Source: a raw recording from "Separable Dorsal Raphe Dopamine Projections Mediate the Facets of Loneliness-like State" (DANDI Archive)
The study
The authors image central amygdala neurons in freely moving DAT-Cre mice whose dorsal raphe dopamine neurons express red-light-gated ChrimsonR or a tdTomato control. Mice are tested group-housed, with or without red light on dopamine axons in the amygdala, and after 24 h of isolation.

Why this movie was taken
It is one of many sessions for comparing these conditions. Male C401 (subordinate rank, ChrimsonR) is group-housed, red light off. Each session has 5 min of three-chamber exploration, then 10 min with an unfamiliar juvenile mouse under one cup and a new object under another. Neurons express GCaMP7f (brighter when active), seen by one-photon miniature microscope through a GRIN lens. Left: spatially filtered fluorescence. Right: same field, each pixel minus its 25th percentile in the clip, lightly smoothed, on a narrow intensity range. Any outer ring is the lens rim and can flicker with motion; dark halos round active cells come from the filter. The authors had motion-corrected the movie. The 59.7 s excerpt starts 8.7 min into a 16 min recording, by protocol in the juvenile/object phase; approach times are not given. 200 frames, about 0.3 s apart, each averaging 6 raw frames. No scale. The excerpt was not chosen for its content and may be uneventful.

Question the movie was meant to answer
How does central amygdala activity vary while a group-housed mouse, without stimulation, can explore a juvenile and an object?

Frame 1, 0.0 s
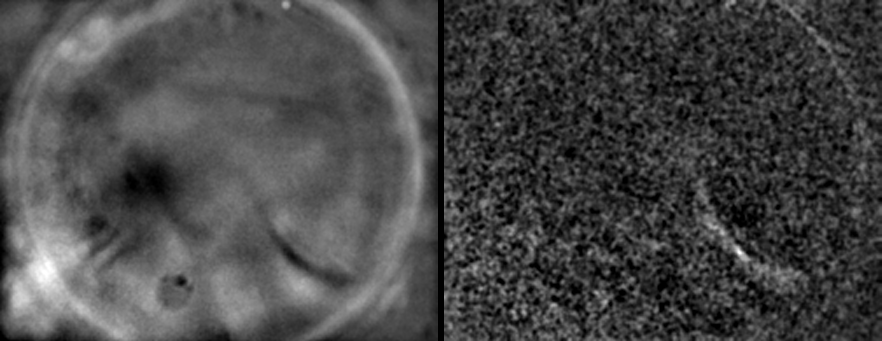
The central amygdala is mostly GABAergic: its neurons inhibit one another locally and project to brainstem, hypothalamus and extended amygdala, helping set defensive, appetitive and social responses. Dorsal raphe dopamine axons innervate it and, in other work, have been linked to arousal and to the social drive that follows isolation. Here those axons carry ChrimsonR but receive no red light, and the mouse has company at home, so any activity should reflect the network's own response while a juvenile and an object are available. When a neuron fires, calcium enters and GCaMP7f brightens within a fraction of a second, then fades more slowly, so bursts should appear as compact, soma-sized flashes.

At this moment no neuron stands out as strongly active: above-baseline signal is grainy, and the close-up holds no convincing cell body. Moderate or out-of-focus firing could still be hidden, because one-photon light blends somata with neuropil. The clearest departure from baseline follows a dark, curved line, probably a blood vessel whose haemoglobin absorbs light. An elongated signal hugging that edge suggests a slight tissue shift or a change in vessel calibre rather than spiking. Whether the mouse is near the juvenile cannot be told from this frame.

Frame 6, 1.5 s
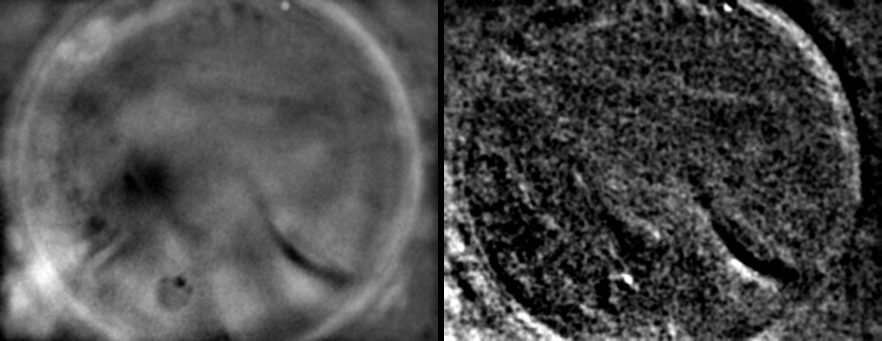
The brain tissue appears to be shifting against the implanted lens, with no clear burst of amygdala firing. The probable vessel is near its baseline position at 0.3 s, displaced by 0.6 s, partly back at 0.9 s, then displaced further through 1.5 s. It darkens along one flank and brightens along the other, as expected if an absorbing vessel moves sideways and uncovers fluorescent tissue. That favours displacement over the calibre change I raised earlier, although a small change in width could accompany it. The lens rim shows the opposite offset, so motion correction has probably split a real tissue-lens movement between the two.

The compact spot in the lower field looks soma-sized, but it abuts a fixed dark speck and appears with the shift, so it is probably uncovered background, not a GCaMP7f transient. A head or body movement could jostle the tissue this way, but the mouse's behaviour is not visible. Weak neuronal activity could be masked.

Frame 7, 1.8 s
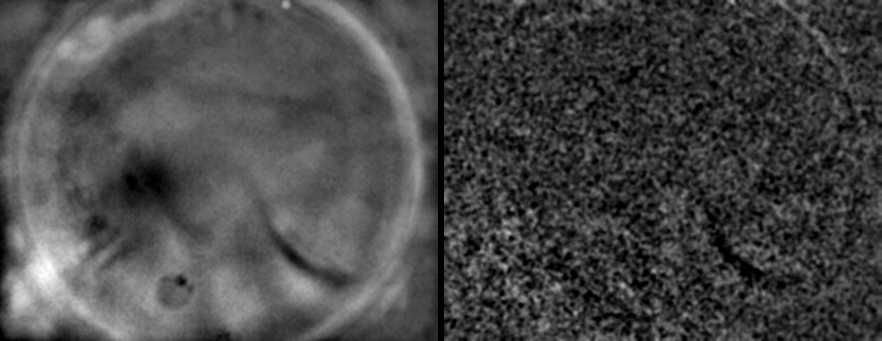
The tissue has sprung back close to its usual position under the lens within about 0.3 s, and the amygdala neurons still show no distinct burst. The bright flank of the probable vessel, the displaced lens rim and the streaks beside it all fade together. Neurons firing independently would not be expected to switch off in step with the rim, so this strengthens the case for a brief mechanical jolt, probably from a head or body movement.

The compact spot beside the fixed dark speck disappears in the same step, which supports uncovered background over a GCaMP7f transient. Its speed alone would not settle this, since a weak transient can also fade quickly. The vessel keeps a thin dark trace without a clear bright partner, so a small residual offset or a slight change in blood volume remains possible. With most of the motion gone, only diffuse grain is left and no cell body stands out, although weak or out-of-focus firing could still be missed.

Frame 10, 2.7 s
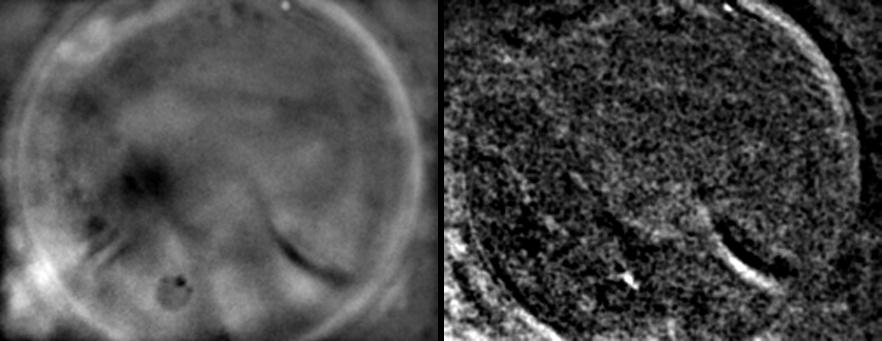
The brain tissue is sliding against the lens again, and amygdala neurons still show no clear burst. The displacement builds in steps: the probable vessel's paired dark and bright flanks are faint at 2.1 s, clearer at 2.4 s and strongest at 2.7 s, and the lens-rim offset grows with them. My "brief jolt" at 1.8 s was therefore too narrow, as the tissue seems to move repeatedly between positions. Repeated head movements or a change of posture could do this. Single breaths or heartbeats are less likely, because in mice they are usually fast enough to be largely averaged out within each frame.

The compact spot beside the fixed dark speck returns and brightens in step with the vessel's flank. This recurrence strongly favours uncovered background over a GCaMP7f transient. Faint elongated patches nearby also emerge as the shift grows, some with dark neighbours, so they are probably displaced tissue edges, though weak firing there cannot be excluded.

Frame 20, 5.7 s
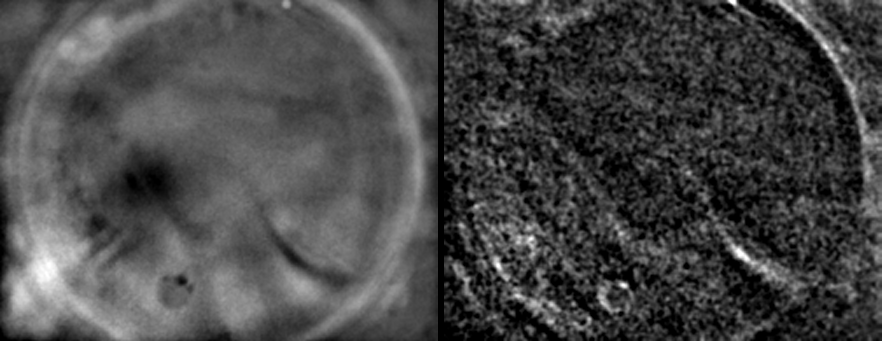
The tissue keeps rocking against the lens, and by 5.7 s it has moved in the opposite direction, still with no clear burst from amygdala neurons. It is near baseline at 3.3 s, displaced through 4.2 s, back by 4.8 s and slightly displaced again at 5.1 s. At 5.7 s the lens-rim offset has reversed, while the probable vessel keeps a bright edge with little dark partner. The small round structure around the fixed dark speck now brightens along much of its outline. A plain sideways shift is enough to do this, because each pixel is compared with its own darker moments, so newly bright edges show strongly and dark ones weakly. Tilt, focus change or vessel narrowing need not be invoked. The round structure also shifts with the rim and against the vessel, so it probably sits on the lens rather than deeper in the tissue. The movement is thus two-way, more varied than the simple shuttling I described at 2.7 s.

A diffuse patch near the lens edge also brightens at 5.7 s. Neuropil or out-of-focus firing could produce it, but its timing with the rim and ring favours movement. A signal outlasting the displacement would support activity.

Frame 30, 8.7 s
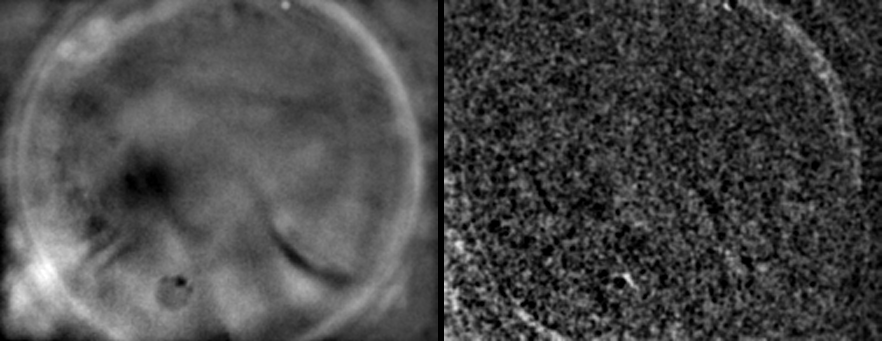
The tissue keeps switching between recurring positions under the lens, and this now argues against activity as the main source of the diffuse patch near the lens edge. The patch is only a trace at 6.3 s and lost by 6.6 s, when the tissue is nearly back. It returns with the rim offset and the vessel's bright flank from 7.2 to 8.1 s, and is gone at 8.7 s. Neuropil firing need not follow tissue position this closely, though movement-linked activity could contribute. At 8.7 s the vessel flank has faded while a softer rim and the spot beside the dark speck remain, so the tissue is in yet another small offset.

One faint, compact patch in the upper field is a better candidate for a neuron. It appears at 6.3 s with little displacement, is not evident at 6.6 or 7.2 s, and returns weakly in the same place at 7.8 and 8.1 s. That could be weak, slightly out-of-focus firing, but it barely exceeds the grain and two of its three appearances coincide with movement.

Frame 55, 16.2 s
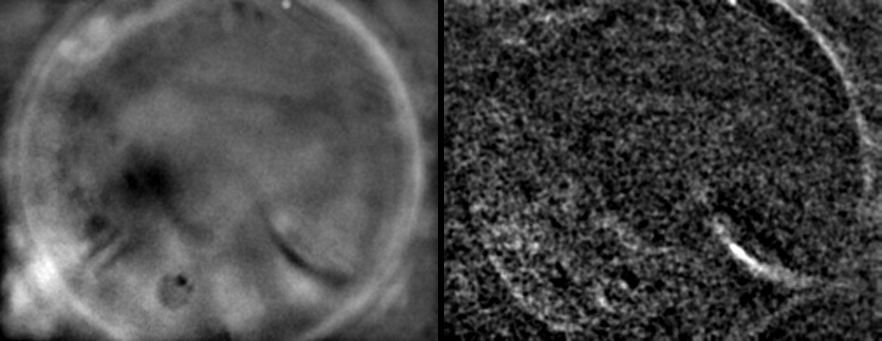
Amygdala activity probably makes a weak first appearance between the small round structure and the probable vessel. A soft-edged patch builds there from about 10.2 s and is visible at 10.5, 10.8 and 11.1 s while the tissue is almost at rest, then fades after 11.4 s. Displacement explains that poorly, so brief firing in an out-of-focus neuron, small cluster or neuropil is plausible; the patch lies beside a fixed bright region, so a slight focus change is not excluded.

The vessel then darkens along its whole length from 11.4 to 12.6 s, with contrast up to about a fifth above its usual value. This outlasts a brief swing at 11.7 s, so extra blood, widening or a focus change must add to movement. By 16.2 s the vessel is at its thinnest and palest, in the reversed offset.

Between 13.5 and 16.2 s the tissue alternates between its two offsets rather than holding one posture. The diffuse patch near the lens edge strengthens with the reversed offset, further weakening a neuropil explanation. The faint upper-field candidate does not clearly reappear.

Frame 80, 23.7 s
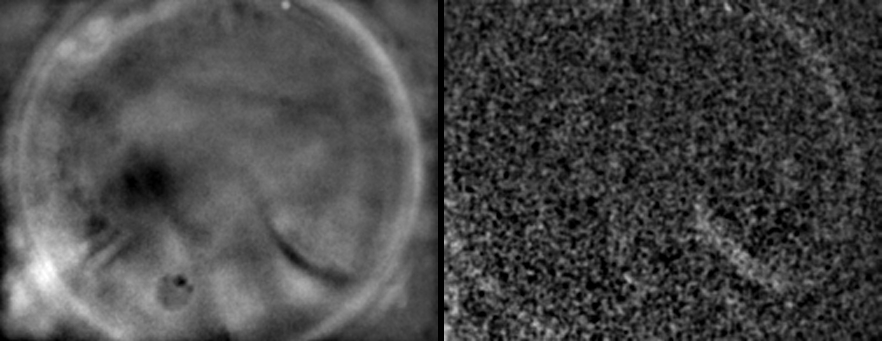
The tissue stays mostly in its reversed offset, then settles, while amygdala neurons give only weak, brief candidates. A soft-edged patch appears in the upper middle of the field at 16.8 s and fades over about a second, although the reversed offset becomes larger afterwards. A short burst in an out-of-focus neuron or neuropil is possible, but it is close to the grain.

The probable vessel is bright at 16.2 s, dark from about 17.1 to 18.0 s, and bright with a dark partner at 18.6 s. The rim remains in the reversed offset from 17.4 to 18.9 s, so the darkening is not a return swing. More blood in the vessel, widening or a focus change is needed.

Another faint, compact patch lies between the vessel and the nearby lens rim from about 18.3 to 19.8 s. It stays visible when the offset briefly reverses at 19.2 and 19.5 s, which favours activity over displacement, and is not evident by 21.3 s. By 22.5 s the tissue is nearly at rest and the diffuse patch near the lens edge has gone. At 23.7 s the vessel is faintly and broadly brighter, which a small focus change, slightly less blood or residual movement could explain.

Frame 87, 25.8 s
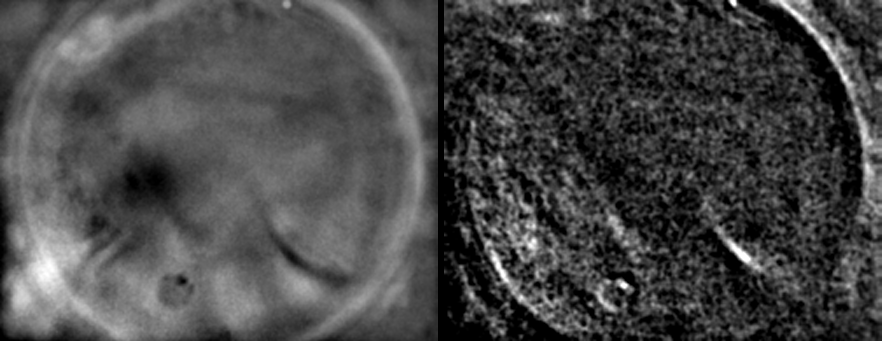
The tissue rocks through both of its main offsets in about two seconds, and amygdala neurons still show no convincing burst. It jumps by 24.0 s, relaxes almost to its usual position by 24.6 s, shifts more weakly at 25.2 s and is nearly back at 25.5 s. By 25.8 s it has swung the opposite way, with the rim offset reversed, the vessel bright and the round structure outlined. A head turn followed by a counter-movement could do this, but the behaviour is unseen.

The diffuse patch near the lens edge now gives its clearest test: its area is mostly darkened at 24.0 s and bright at 25.8 s. That change of sign with direction fits displaced background better than neuropil firing. The 0.6 s fade after 24.0 s resembles a GCaMP7f decay, but the rim fades with it. The vessel stays darker than usual from 24.0 to 25.2 s, even near rest at 24.6 and 24.9 s, so extra blood, slight widening or a focus change probably adds to the movement. None of the earlier neuron candidates clearly returns.

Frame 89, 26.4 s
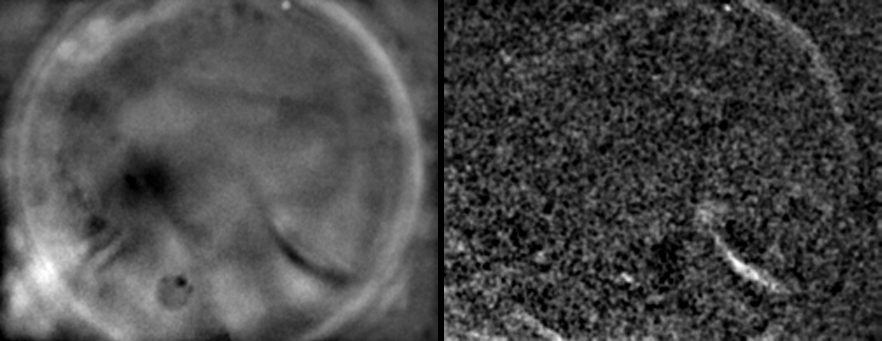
The tissue relaxes quickly from its reversed offset, but the probable vessel does not return to baseline with it, and amygdala neurons still show no convincing burst. By 26.1 s the rim offset, the outline of the round structure and the diffuse patch near the lens edge have largely collapsed together. That 0.3 s loss again fits displaced background better than neuropil firing.

The vessel stays bright, and by 26.4 s the signal follows more of its curve, with no strong dark partner, while the rim is faint and softer. A different small offset, tilt or focus change probably explains this. Narrowing or less blood in the vessel would also reduce absorption and now deserves more weight, though the remaining rim signal means motion is not excluded.

A small diffuse patch at the vessel's inner end, faint at 25.8 s, is clearer at 26.1 and 26.4 s. Weak neuronal firing is possible, but its continuity with the vessel favours a vascular or movement origin.

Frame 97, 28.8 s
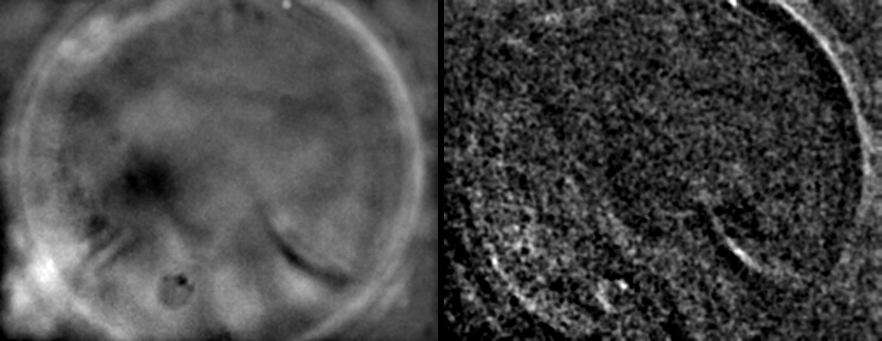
Amygdala activity probably appears weakly in mid-field while the tissue keeps rocking against the lens. A faint, soft-edged patch is present from about 27.0 to 28.2 s. It spans near-rest at 27.0 and 27.3 s and a strong offset at 27.9 s without changing place, which displacement alone should not allow. Brief firing in an out-of-focus neuron, small cluster or neuropil is plausible, though it stands only a little above the grain and is largely gone by 28.5 s.

The rim offset strengthens at 26.7 s, nearly vanishes by 27.3 s and returns at 27.9 s. It has already reversed by 28.2 s and grows further by 28.8 s, as the diffuse signal near the lens edge strengthens, which again suggests displaced background.

The probable vessel stays bright-edged, even when the rim is almost neutral at 27.3 s, but that remnant is short and weak. Slight narrowing or reduced blood content could contribute. However, its repeated strengthening with displacement favours motion, and a baseline taken from each pixel's darker moments can leave a vessel edge bright at rest. This tempers the extra weight I gave to a vascular change at 26.4 s. The patch at the vessel's inner end is lost by 27.3 s.

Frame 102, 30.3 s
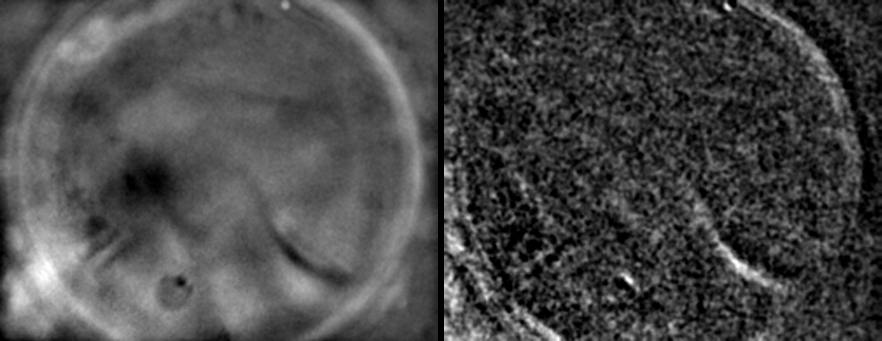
The tissue completes one swing under the lens, rests briefly and swings back, while amygdala neurons still show no convincing burst. The reversed offset peaks at 29.1 s, decays through 29.4 s and is almost gone at 29.7 and 30.0 s. By 30.3 s the rim offset has flipped. The probable vessel is nearly neutral during the pause, and its bright edge then appears to lie on the opposite flank from 28.8 s. That explains why it brightens in both offsets and makes constriction or lower blood content less necessary than I suggested at 26.4 s. A head turn and counter-turn could drive this, but behaviour is unseen.

A roughly soma-sized spot near the lens edge looks neuron-like at 29.1 s. However, it sits beside fixed streaks, peaks with displacement, is largely lost by 29.4 s, and its area darkens at 30.3 s, so it is probably a displaced bright edge. The quiet pause is more informative: with little motion, no soma or slow GCaMP7f decay stands out, although weak firing could remain within the grain.

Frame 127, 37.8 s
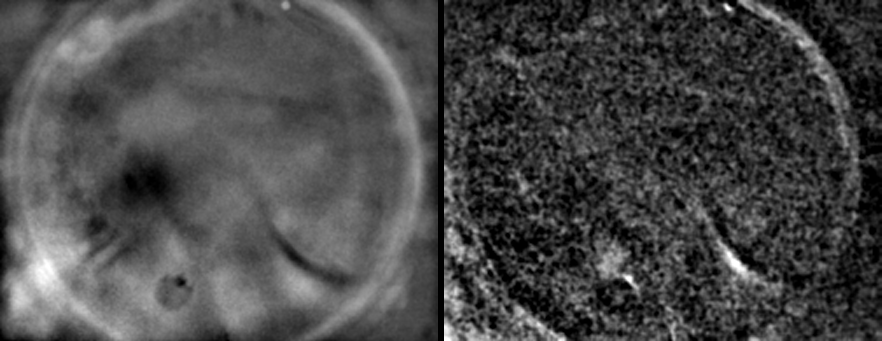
The best candidates so far for amygdala activity have appeared at two neighbouring sites. One is a rounded, soft-edged patch just above the small round structure, beside the recurring spot at its dark speck. It is absent during the near-rest period at 31.5 and 32.7 s, emerges between about 35 and 36 s and is clear by 36.9 s and at 37.8 s. The other lies between the round structure and the probable vessel, where a weak patch was seen near 11 s; it rises at 36.0 s, peaks near 36.3 s and is fading by 37.8 s.

Similar rim offsets at 30.3 and 34.2 s produced neither, and both patches are visible at 36.9 s, when the tissue has briefly moved to the opposite offset. Displacement therefore explains them less well than it explained earlier patches. Firing in slightly out-of-focus neurons or small clusters could raise GCaMP7f this way; the blurred outlines also allow neuropil.

The probable vessel darkens strongly at 36.6 s while the rim offset is modest, so more blood, widening or a focus change may contribute. If the patches outlast further movement and fade gradually, activity would be better supported. Whether they relate to the juvenile is unknown.

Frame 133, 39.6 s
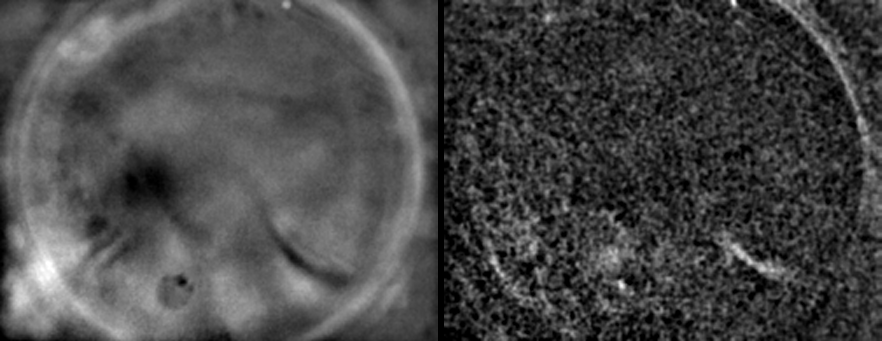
An amygdala source now probably is active: the soft-edged patch above the small round structure passes the test I set at 37.8 s. It stays in the same place from 37.8 to 39.0 s and remains at 39.3 s, when the tissue is almost back at rest, with the rim nearly neutral and the probable vessel faint. The neighbouring spot at the dark speck vanishes at that moment, as displaced background should. By 39.6 s the tissue has swung into the opposite offset, yet the patch is still there, almost as bright though less crisply outlined.

Sustained or repeated firing fits this better than movement. The signal has held near its plateau for over 2 s, longer than a single brief burst would usually leave. One out-of-focus neuron, a small cluster or local neuropil could be responsible. A slow local change in blood absorption is less likely but possible. The second patch, nearer the vessel, persists only weakly.

A fainter patch also shows in the upper field around 39.3 s, at the same place as the candidate of 6.3 to 8.1 s, but it barely exceeds the grain. No widespread recruitment is visible, and any link to the juvenile is unknown.

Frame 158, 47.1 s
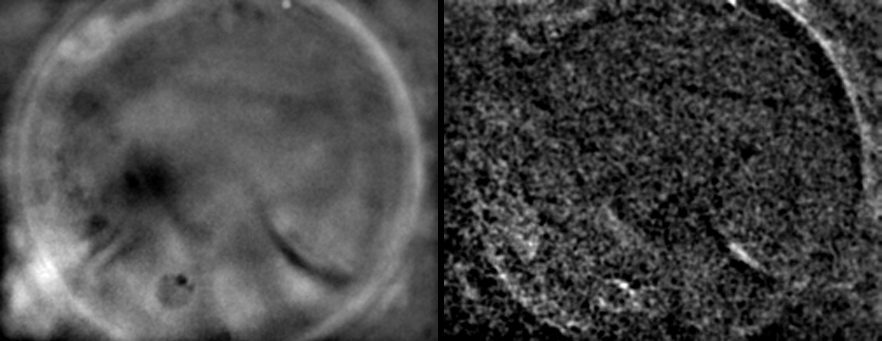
Amygdala activity probably continues and briefly extends to other sites before fading. The patch above the small round structure holds its brightness to about 40.2 s, then declines slowly: it has lost about half its rise by 43 to 44 s and is near baseline by 47.1 s. Lasting about 11 s in all, across tissue positions, it fits sustained or repeated firing that wanes, rather than the decay of one GCaMP7f transient.

At 41.7 s a soft-edged patch begins in the upper field, peaks at 42.0 s and falls to about half within a second, with a trace until about 44 s. The rim offset is weak and the course is smooth, so this is the cleanest transient-like event so far: probably a shorter burst in an out-of-focus neuron, small cluster or neuropil. A fainter, broader signal beside the probable vessel rises at the same moment and fades over about 2 s. The vessel darkens only slightly then, so shared activity at the two sites is plausible, though focus or blood content may contribute.

By 45.9 and 47.1 s the tissue has returned to its reversed offset. The signal near the lens edge brightens with the vessel edge and round outline, again favouring movement over new firing. Any link to the juvenile remains unknown.

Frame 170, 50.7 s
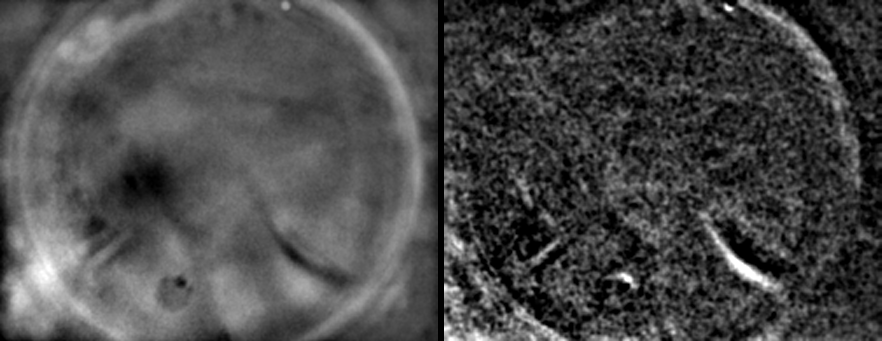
Amygdala activity remains sparse, with a recurrent site becoming active between the small round structure and the probable vessel. A soft-edged patch there is only suggested at 48.9 s, then rises through 49.2 and 49.5 s and is clearest at 49.8 and 50.1 s. Similar offsets at 47.1 and 48.3 s did not clearly produce it. The same place brightened near 11 s, with the tissue almost at rest, and at 36.3 s, in the other offset. That makes repeated firing in an out-of-focus neuron, small cluster or neuropil more likely than displacement. It lies beside a fixed bright region, however, and is not distinct once the tissue moves at 50.7 s, so movement may shape part of its time course.

The tissue holds its reversed offset, eases at 48.9 s, returns to it by 49.5 s, then swings strongly the opposite way by 50.7 s. The diffuse signal near the lens edge fades, returns and gives way to darkening in step, as displaced background should. The vessel's bright edge with its dark partner, and the streak at 50.7 s, are likewise probably motion. The earlier active patch above the round structure does not clearly recover.

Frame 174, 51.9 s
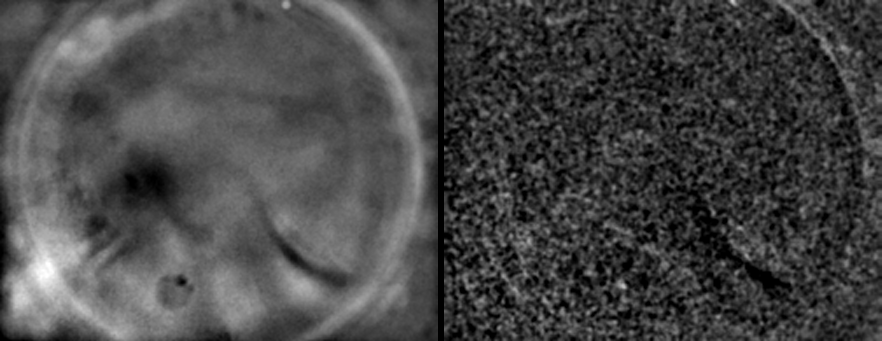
The tissue completes its swing under the lens and springs back, leaving no distinct amygdala burst behind. Displacement peaks at 51.0 s, when the lens rim, the probable vessel's paired flanks and the spot beside the dark speck are all strong. It eases by 51.3 s and has largely collapsed by 51.6 s. That shared loss within 0.6 s again fits mechanical relaxation, probably after a head or body movement.

The vessel then stays dark through 51.9 s, with only a faint bright flank and a thin rim offset. It is back close to its usual position, so displacement does not explain this. It absorbs more light than it did at 51.0 s, as it would with extra blood or slight widening, although a small focus change could do the same.

Near rest, the patch between the round structure and the vessel does not return. About 1.5 s after its last clear appearance, a GCaMP7f transient could simply have decayed, so this does not count against activity there. Weak firing could still be hidden in the grain.

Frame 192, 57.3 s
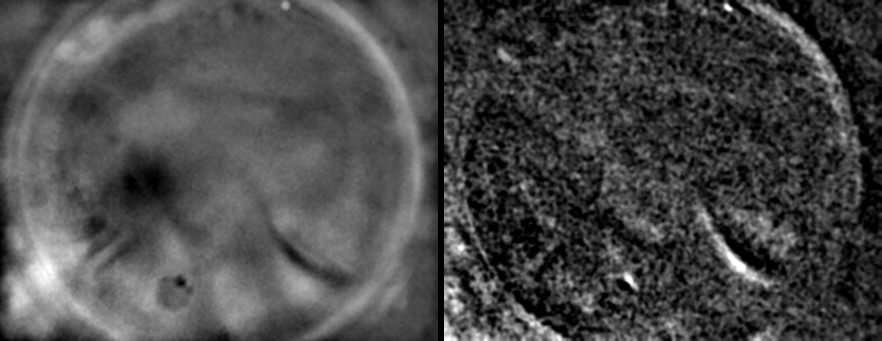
Amygdala activity probably picks up again at several sites while the tissue keeps rocking. The strongest is a soft-edged signal between the probable vessel and the nearby lens rim. It is absent near rest at 52.8 s, begins by 53.1 s, peaks at 53.7 s and never disappears before 57.3 s. It resolves into two neighbouring compact spots that keep their places through offsets in both directions and near rest at 55.2 s. Repeated or sustained firing in two out-of-focus neurons or small clusters, or in neuropil, fits better than displacement. The signal adjoins the vessel's moving flank, so focus or blood content may still contribute.

An upper-field patch starts at the same moment. It is clear at 53.1 to 53.7 s and again at 54.6 to 55.2 s, when the rim is almost neutral, then declines through 56 s, so it is probably activity too; this is the place of the weak candidate at 6.3 to 8.1 s.

Above the round structure, where activity was likely earlier, the signal climbs steadily from about 53.5 s to a peak near 56.4 s and persists at 57.3 s. A fourth, weaker site in mid-field, seen near 27.5 s, returns from 56.1 s. This is the broadest overlap of sites so far, though still local. Any link to the juvenile remains unknown.

